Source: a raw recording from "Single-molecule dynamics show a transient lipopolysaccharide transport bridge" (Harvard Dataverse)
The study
The authors label one subunit of the machine that carries LPS from the inner to the outer membrane (LptA, B, C, D or E) and film single molecules by TIRF, which lights only the side of each cell next to the coverslip. Fast recordings are for tracking; slower ones are for spot lifetimes.

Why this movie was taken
It is one of several uninduced controls for cells with arabinose-inducible LptC(G153R), a mutant with disrupted binding to LptA; matching movies have arabinose. Bacteria are inferred to be live E. coli. Yellow to white: labelled LptB, the cytoplasmic ATPase of the inner-membrane complex (file name says JF dye; tag and exact dye unknown). Blue: cell bodies from one phase-contrast still taken about 25 s earlier, repeated in every frame and possibly slightly offset. No stimulus. 150 frames, 0.10 s apart, 0 to 15.2 s of a 51 s recording; spot-rich 30.7 µm crop, 0.080 µm per pixel, smoothed, background-subtracted, fixed contrast, no bleach or drift correction. Spots can also vanish by bleaching, blinking or leaving the lit zone; some may be dye on the glass.

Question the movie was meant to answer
How do individual LptB spots behave over time in cells where the mutant LptC has not been induced, as a baseline for induced cells?

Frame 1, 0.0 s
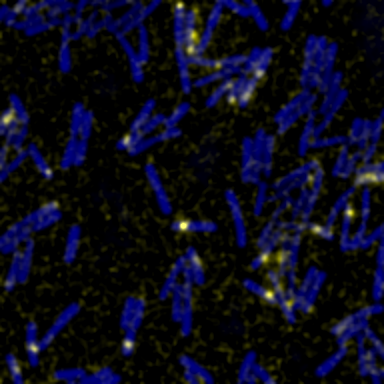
LPS is finished at the inner membrane of E. coli and must cross the periplasm to reach the outer leaflet of the outer membrane. From other work, two LptB ATPases sit beneath LptF and LptG; their ATP cycle extracts LPS and pushes it through LptC, along a periplasmic bridge of LptA, to LptD and LptE in the outer membrane. LptB has no membrane anchor of its own, so a labelled copy reports where the inner-membrane complex is, or a free copy in the cytoplasm. A complex tied into a bridge should be held nearly still, whereas an unbridged one should diffuse in the membrane. LptC(G153R) would weaken the LptC–LptA link, but here it is uninduced, so the cells should show the baseline mix of the two.

At this moment detectable LptB is sparse. Most cells show no distinct spot, and several carry one compact focus, such as the lone cell with a bright spot near one pole. Such a focus is probably one or a few molecules that moved little during the exposure. One cell at the edge of the field instead has signal drawn out along its length, consistent with several molecules or with moving ones. A single frame cannot separate bridged from freely diffusing complexes; persistence in place will be the test.

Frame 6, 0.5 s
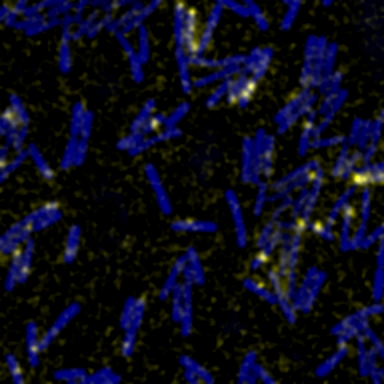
Over this half-second, labelled LptB already shows more than one kind of behaviour. In the crowded group, the focus near one cell's pole and another in a slender neighbouring cell hold their places within about a pixel or two while their brightness fluctuates. This is what LptB in bridged complexes should look like, although half a second is too short to prove tethering.

In a nearby cell, by contrast, a focus steps along the cell frame after frame, ending roughly 1 µm from where it began, and fades. The lone cell's focus shifts about 0.5 µm toward midcell, then dims sharply. Such excursions suggest unbridged complexes diffusing in the membrane, or LptB not held by LptFG; the fading may be bleaching, blinking or leaving the lit zone, so it need not mean dissociation.

The cell with drawn-out signal gains a bright focus toward one end by 0.2 s that persists, possibly a slowed molecule or several overlapping. New foci elsewhere cannot be linked to those that vanished.

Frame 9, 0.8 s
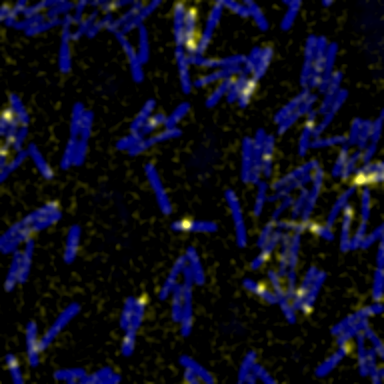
LptB can pause after travelling, so a still focus need not have been bridged from the start. In the crowded group, the focus that had just moved about 1 µm along its short, slanted cell brightens again from 0.6 s and then keeps within about 0.1 µm through 0.8 s. An unbridged complex that slowed, or was caught by a bridge, would look like this, though 0.3 s is too brief to choose.

In the lone cell, LptB that had nearly faded re-forms a compact, bright focus by 0.8 s, within about 0.4 µm of where it dimmed. If this is the same molecule, the dimming was not bleaching: it blinked, left the lit zone or moved too fast to form a sharp spot, then slowed. Another labelled copy arriving there would look the same.

The focus near a neighbouring cell's pole persists but weakens, and the slender cell's focus holds its place; these remain the better candidates for bridged complexes. At the end of a crossing cell, LptB dims at 0.7 s and is bright again at 0.8 s while a focus beside it is lost, and two new foci emerge in a pair of adjacent cells from 0.7 s. Such turnover could reflect mobile LptB or dye photophysics; it does not measure bridge breakage.

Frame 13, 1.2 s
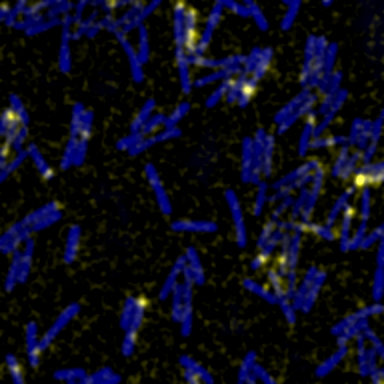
Labelled LptB now separates more clearly into held and fleeting copies. The focus in the slender cell of the crowded group keeps its place within about 0.1 µm in every frame, and in a separate cluster two neighbouring peaks give way to one compact spot by 0.9 s, which then holds similarly still. Both fit LptB in bridged complexes, although other confinement, or dye stuck to the glass, could also hold a spot still. The focus near a neighbouring cell's pole also survives, but wanders a few tenths of a micrometre, so it is less convincing.

The short cell's focus, which paused after its journey, stays bright until 1.0 s, then fades, leaving a faint remnant by 1.2 s. The paired cells' new foci have gone within 0.2 s. The lone cell's LptB again shifts about 0.5 µm toward midcell as it dims, as it did in the first half-second, and is lost by 1.1 s; a mobile copy leaving the lit zone or blurring would do this, though bleaching may have ended it. None of these losses identifies complex release.

At the field's edge, the cell's bright focus dims through 1.0 s and returns at the same end, so its earlier persistence was not continuous. Blinking, or another LptB copy arriving, could explain this.

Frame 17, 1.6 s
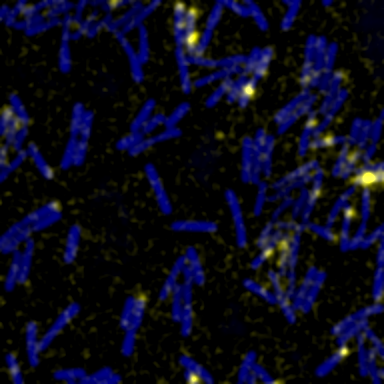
LptB keeps its mixed behaviour, and the held copies gain time: the slender cell's focus stays within about 0.2 µm in every frame, as does the compact focus in the separate cluster, despite dimming at 1.5 s. Both still fit bridged complexes. However, a faint spot appears by 1.3 s where no cell lies and holds just as still, probably dye on the glass, so stillness alone cannot prove tethering.

The edge cell's LptB is less fixed than its earlier persistence suggested. From 1.4 s its signal brightens, lengthens and shifts about 0.6 µm inward from the end. One complex sliding along the membrane, or a second copy joining an overlapping one, would look alike.

In the crowded group, a focus near one cell's pole blurs at 1.4 s, sharpens at 1.5 s, then shifts about 0.4 µm, while its neighbour's signal smears out. This suggests mobile, probably unbridged LptB, although overlapping molecules could also contribute.

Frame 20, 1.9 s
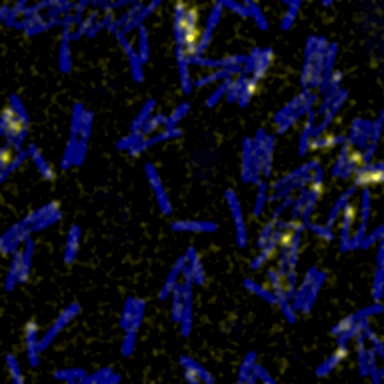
LptB keeps exchanging between diffuse and compact appearances while a few copies stay put. In the crowded group, the smeared signal beside one cell's pole gathers by 1.7 s into a bright focus that holds within about 0.2 µm through 1.9 s, as its neighbour fades. An unbridged complex may have slowed or been captured into a bridge, but several overlapping molecules, or a new arrival, could also do this.

The slender cell's focus stays in place, brightest at 1.8 s, extending its record as a candidate bridged complex. In the edge cell, the intense LptB signal dims and spreads along the cell, its peak ending about 0.6 µm from its 1.6 s position. This favours mobile LptB, probably several copies, over one fixed complex.

The spot lying off the cells weakens from 1.7 s and is gone at 1.9 s. If it was dye on the glass, bleaching or blinking alone can erase a stationary spot, so spot lifetimes are not bridge lifetimes.

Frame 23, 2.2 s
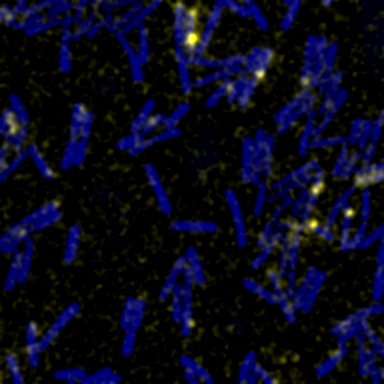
LptB stays held in the slender cell while most neighbouring foci disperse, so the contrast between confined and mobile copies sharpens. The slender cell's focus appears slightly elongated at 1.9 s, then stays compact within about 0.1 µm through 2.2 s, still consistent with a bridged complex. The other compact candidate, in the separate cluster, had kept within about 0.2 µm for a second but dims sharply at 2.0 s and is gone by 2.2 s, when a focus stands farther along the same cell. Bleaching, blinking or release could each end such a record.

In the crowded group, the focus near another cell's pole survives but wanders a few tenths of a micrometre. Two bright foci blur at 2.0 s and are gone by 2.1 s, weakening the suggestion that recently gathered LptB had been captured for long. In a short cell, two foci give way to one, then to a smear along the cell, then to nothing; mobile LptB would do this, though bleaching may finish it. A bright focus appears elsewhere at 2.2 s, but cannot be linked to those lost.

At opposite extremes, one edge cell's LptB resolves from several peaks into an intense focus, probably overlapping molecules, while another's spreads thinly along its length.

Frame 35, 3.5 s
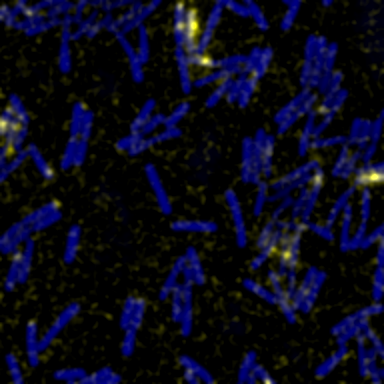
The most firmly held LptB first loosens and then disappears. The slender cell's focus keeps within about 0.1 µm through 2.6 s, dims at 2.7 s, and by 3.0 s has moved about 0.35 µm along the cell; it is absent from 3.1 s to the end of this interval. A complex that came off its tether and then diffused away, left the lit zone or bleached would behave like this, although so small a shift could also be a second copy overlapping as the first went dark. The record therefore gives about 2.6 s of firm residence for a candidate bridged complex, and its ending need not be bridge breakage.

LptB near the neighbouring cell's pole survives to 3.5 s but drifts about 0.6 µm, which fits confined or slow movement better than a rigid tether. At a more isolated cell's tip, a dim focus holds throughout, as it has since the start, so it is already a longer record than the slender cell's.

Along one cell of another group, the brightest LptB spot shifts between sites over 2.2–2.9 s and then weakens, consistent with mobile copies or blinking. The edge cell whose LptB was thinly spread forms an intense focus by 2.9 s, smears at 3.1 s and refocuses, suggesting repeated overlap or transient slowing rather than stable capture.

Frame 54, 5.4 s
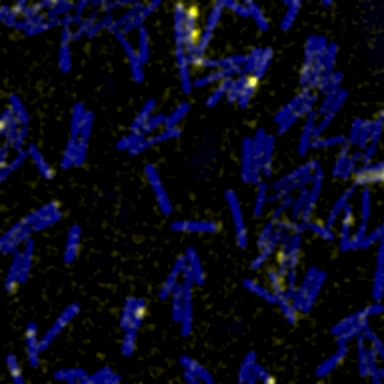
LptB returns to the slender cell that lost it. From 3.9 s, after about 0.8 s without a detectable focus, LptB is again visible within about 0.3 µm of its earlier site. It first ranges over roughly 0.6 µm, then from 4.8 s stays nearer to where it was last seen before vanishing. A dye leaving a dark state would look like this, as would a new copy engaging the same region; either way, the earlier disappearance was not proof of release.

Long-held LptB continues at the isolated cell's tip, now over 5 s in place. At a pole of the heavily labelled cell on the upper edge, LptB keeps within about 0.1 µm from 0.2 s while other peaks shift along that cell. In the upper cluster, an elongated signal at 4.1 s tightens into a focus that stays within about 0.2 µm while fading and recovering. All fit bridged complexes, although polar confinement or stuck dye could look similar.

In the crowded group, LptB in one cell shifts about 0.4 µm near 3.8 s, settles, and is gone by 5.2 s. In a crossing cell, LptB forms a focus at 4.7 s that keeps within about 0.4 µm, brightens to 5.3 s, then is lost, suggesting brief confinement. The right-hand edge cell's LptB repeatedly refocuses and spreads, again favouring several mobile copies.

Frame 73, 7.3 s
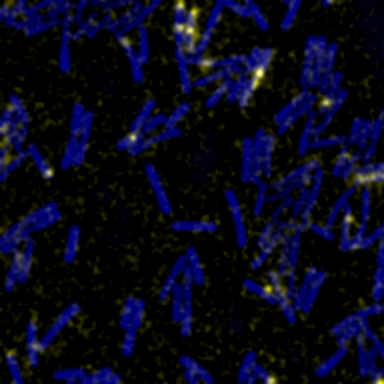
LptB at long-held sites now behaves in two ways: most copies stay, and one is lost in place. A focus at the tip of a paired cell, next to the isolated one, had been detectable within about 0.2 µm since the start; it disappears at 6.7 s without moving and does not return in this interval. Abrupt loss at a fixed site is what bleaching of very few dyes would produce, and release followed by fast diffusion cannot be excluded. The isolated cell's tip focus continues, now about 7 s in place, as does a focus at a pole of a cell on the field's edge. The slender cell's regained LptB also persists, wandering a few tenths of a micrometre, so it is held less tightly than in the first 2.6 s.

In the upper cluster, the focus I took as anchored shifts a little and is lost by 5.7 s. Bright LptB signal then recurs at several places along that cell from 6.6 s, near the old site at 7.0 s and about 0.7 µm away at 7.3 s. Several mobile copies crossing one spot explain this better than one rigid tether.

The right-hand edge cell's LptB gathers and spreads several times between 6.2 and 7.0 s, its peak moving by up to about 1 µm, so no gathering lasts more than a few frames. These are probably overlapping, unbridged copies rather than stable capture.

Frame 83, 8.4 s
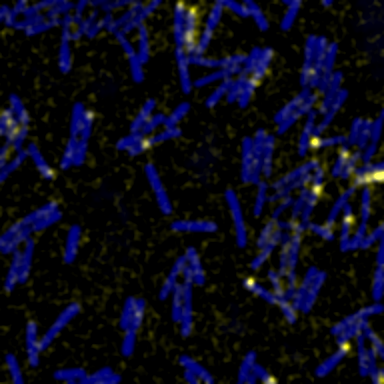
LptB shows its two behaviours side by side, and a new held copy appears. In the slender cell that lost and regained its LptB, the focus now stays within about 0.1 µm for the full 1.1 s, tighter than in the preceding seconds, and has been present since 3.9 s. In a short cell just above the crowded group, signal spreads along one end at 8.0 s, condenses into a bright focus by 8.1 s and keeps within about 0.1 µm through 8.4 s, as a diffusing complex caught by a bridge might. The isolated cell's tip focus survives, sometimes dimly, now over 8 s. All are candidates for bridged complexes, though polar confinement or stuck dye could also explain them.

Below the crowded group, a focus partway along a slanted cell is lost by 7.7 s. Faint signal returns nearer the pole at 8.1 s, then moves about 0.8 µm in 0.3 s and sharpens at the tip. If it is one molecule, it is probably an unbridged copy diffusing, then slowing or being briefly confined.

In another cell, a focus appears at the pole by 7.7 s, is missing at 8.1 s and is back in place at 8.2 s. Blinking of a held LptB explains this most simply, reinforcing that disappearance is not release.

The upper cluster's drawn-out signal mostly fades by 7.5 s, while the edge cell's LptB regathers at 8.4 s, again suggesting mobile copies.

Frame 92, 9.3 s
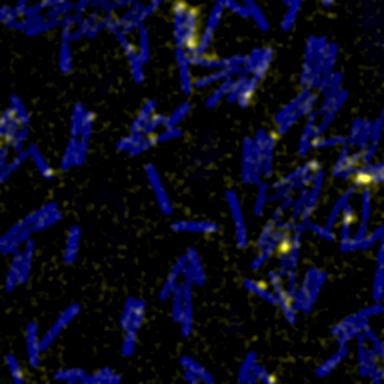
LptB at the slanted cell's tip is only briefly confined. Its focus dims and blurs by 8.7 s and is lost by 8.8 s; a focus about 0.9 µm from that tip at 9.3 s could be that molecule returning from diffusion or another copy. By contrast, LptB in the slender cell stays within about 0.1 µm in every frame, some 5 s after it was regained. The short cell's focus above the crowded group has now held within about 0.1 µm for over a second, and the isolated cell's tip focus passes 9 s. All remain candidate bridged complexes, without excluding polar confinement or stuck dye.

At one pole near the crowded group, LptB flickers in place, which photophysics could explain. At a neighbouring pole, a focus sharpens at 8.9–9.1 s, then weakens, too briefly to suggest stable capture. Inside the group, a faint spot brightens in place from 9.2 to 9.3 s, possibly an arriving copy slowing or a dye recovering.

The right-hand edge cell's LptB, peaked far along the cell at 8.4 s, spreads and then gathers by 8.8 s near the visible cell end, about 1.5 µm away, where it stays within about 0.5 µm through 9.3 s. One copy slowing there is possible, but several overlapping ones remain likelier.

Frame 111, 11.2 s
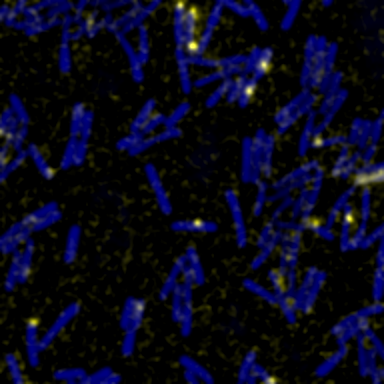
LptB's held population gains time. In the slender cell, LptB stays within about 0.1–0.2 µm in every frame, roughly 7 s after it was regained. In the short cell above the crowded group, the focus holds for about 3 s, with one shift of about 0.25 µm along the cell near 10.0 s, so its anchor, if any, can move or slip. The isolated cell's tip focus reaches about 11 s, and the edge-of-field polar focus also persists. All fit bridged complexes, though polar confinement or stuck dye remains possible.

In the curved cell of the crowded group, a focus is seen at 10.2 s, missing for 0.3 s, then found nearer the other end, about 1.1 µm along the cell by 10.9 s. An unbridged complex diffusing in the membrane would do this, but the gap means another copy could have taken over. A separate focus at the end of a crossing cell appears by 10.8 s and stays within about 0.4 µm. Lower in that group, the bright focus is missing at 9.9 s, returns within about 0.5 µm, and fades by 10.8 s, so blinking followed by bleaching could explain it as well as release.

In the lone horizontal cell, LptB spreads along the length at 9.6 s, appears briefly near midcell, is lost, and re-forms a midcell focus from 10.5 s, perhaps a copy slowing or being captured. The edge cell's LptB keeps alternating between spread and gathered.

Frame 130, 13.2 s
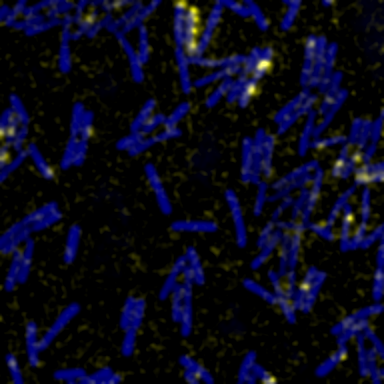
LptB's held and mobile populations separate further, and one held copy reaches its end. In the short cell above the crowded group, the focus brightens about 1.5-fold at 11.7–11.9 s, as if a second copy overlapped it, nearly vanishes at 12.2–12.4 s, returns to the same place and is only a dim, displaced remnant at 13.2 s. That is about 5 s near one site, interrupted in a way blinking would explain. In the slender cell, LptB stays within about 0.1-0.2 µm, some 9 s after it was regained. The isolated cell's tip focus, though often dim, reaches about 13 s, and the edge-of-field polar focus also persists. All remain candidate bridged complexes, with polar confinement or stuck dye still possible for the polar foci.

The lone horizontal cell argues against the lasting capture I suggested: its midcell focus is gone by 11.5 s. Signal reappears about 0.6–0.9 µm along the cell at 12.2 s, brightens at 12.3–12.7 s and is lost by 13.2 s. A diffusing copy that slows repeatedly, or a second LptB, could produce this.

In the cluster of crossing cells, LptB near one pole stays concentrated while a neighbouring focus smears, splits and regathers, suggesting several mobile copies. The edge cell's LptB peak keeps shifting and spreading, as mobile copies would.

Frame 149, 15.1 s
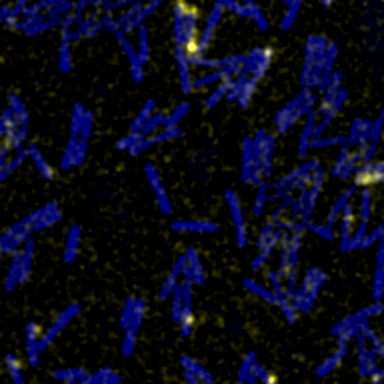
LptB keeps both populations to 15.1 s. In the slender cell, LptB holds its site, though dimmer, giving roughly 11 s since it was regained. The isolated cell's tip focus has now been present for about 15 s, and the edge-of-field polar focus for about 13 s. These are still the best bridged candidates, with the same caveats.

In a short cell below, LptB stays within about 0.2 µm from 13.2 to 14.8 s, then is gone at 15.1 s, leaving faint signal along the cell. In the cell beside the slender one, a second focus appears at 13.7 s, shifts about 0.4 µm, then holds for about a second before vanishing at 14.9 s. Bleaching, blinking or release could end either record.

At one pole of the central group, by contrast, a focus shifts about 1 µm inward over 14.1–14.8 s, as unbridged LptB could. The lone horizontal cell's LptB returns between midcell and the same pole at 13.7–14.0 s, close to its previous site, and is lost again. In the cluster of crossing cells, the polar signal I called concentrated is lost at 14.2 s and recovers only from about 14.7 s, favouring mobile copies or blinking.

If LptC(G153R) weakens bridging, induced cells should show fewer long-held copies; this movie alone cannot test that.

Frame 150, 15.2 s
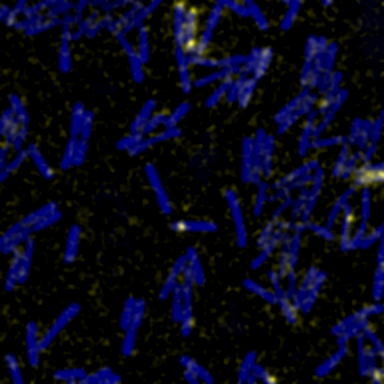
LptB's held copies outlast this final 0.1 s while others brighten or disappear, so the excerpt ends with the same mix. In the slender cell, LptB stays compact in place and slightly brighter, and the foci at the isolated cell's tip and the edge-of-field pole remain, dimmer. They are still candidate bridged complexes, with the same caveats.

In the upper cluster of crossing cells, a compact polar focus is lost, leaving faint signal along about 2 µm of the cell. That faint signal was already there 0.1 s earlier and does not rise as the focus goes, so the frames do not show the focus spreading; bleaching, blinking or leaving the lit zone would suffice, with other LptB copies supplying the faint signal.

In the lone horizontal cell, LptB forms a bright focus near one pole where none was visible. An arriving, slowing copy or a dye leaving a dark state would look alike. Two foci in small cells at the opposite side vanish, but single-frame loss cannot show release.

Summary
From other work, LptB's ATP cycle, through LptF and LptG, drives LPS out of the inner membrane and along a bridge of LptC, LptA and LptD (PMC7237710). LptB tied to a bridge should stay nearly still, whereas unbridged complexes should diffuse and free LptB should move faster still. Through this excerpt, the uninduced cells showed both confined and mobile LptB, and most cells showed few or no distinct foci.

One slender cell at the right shows the held state best, and its limits. LptB kept within about 0.1 µm through 2.6 s, shifted about 0.35 µm by 3.0 s and was absent until 3.9 s. A focus then returned within about 0.3 µm, wandered, and from about 7.3 to 15.2 s again held within about 0.1 µm. An isolated cell's tip kept a focus throughout, a paired cell's tip lost one in place at 6.7 s, and a short cell above the crowded group held one from 8.0 to about 13.1 s. Elsewhere, LptB moved about 1 µm in the first 0.5 s and then paused, moved 0.8 µm to a pole at 8.1–8.4 s, and repeatedly spread and gathered in the right-hand edge cell. Detectable foci became only about a tenth fewer, with no overall shift between behaviours evident.

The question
The movie answers this partly. Without induced mutant LptC, individual LptB spots ranged from fleeting or moving to held within 0.1–0.2 µm for seconds. The held class is best shown in the slender cell (7.3–15.2 s) and at the isolated cell's tip (0–15.2 s). The mobile class is best shown at 0–0.5 s and 8.1–8.4 s. In a rough count, about 370 tracks lasted at least 0.3 s, and 7 of these lasted at least 3 s with under 0.15 µm of spread; overlap and gaps make these approximate.

Bridging is an inference: a spot off the cells was also still, though only for 0.6 s (1.3–1.8 s), and polar confinement is possible. Bleaching and blinking prevent reading lifetimes as bridge lifetimes. The mutant's effect needs the induced movies. The same rough count gave 6 long, tight tracks in each of two induced fields and 2 and 8 in two more uninduced fields, but the induced fields were more densely labelled, so this neither shows nor excludes a loss.

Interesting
1. Labelled LptB signal was repeatedly strong in two edge cells and in one upper-cluster cell (0.0, 1.6, 5.4, 9.3 and 15.2 s), while many neighbours stayed nearly empty. The unevenness is clear; its cause could be expression, dye entry or cell health. Measuring total LptB, labelling and viability in the same cells would separate these.

2. Several of the longest-lasting foci sat at cell tips, including one pole of the heavily labelled upper-edge cell (0.2–15.2 s), and the lone horizontal cell had a focus near the same pole at 0.0 and 15.2 s. Growing E. coli segregate old outer-membrane proteins towards the poles (PMC9242858), so bridges might persist there, but dye on the glass or polar confinement could do the same and confidence is low. Mapping many tracks against cell outlines, with LptD co-labelled and old poles marked, would test this.

3. LptB reappeared close to where it was lost, in the slender cell after 0.8 s and in the lone horizontal cell several times. Blinking is likeliest; recapture by nearby bridges is a weak guess. Two-colour labelling, or a dye with known dark-state times, would distinguish them.

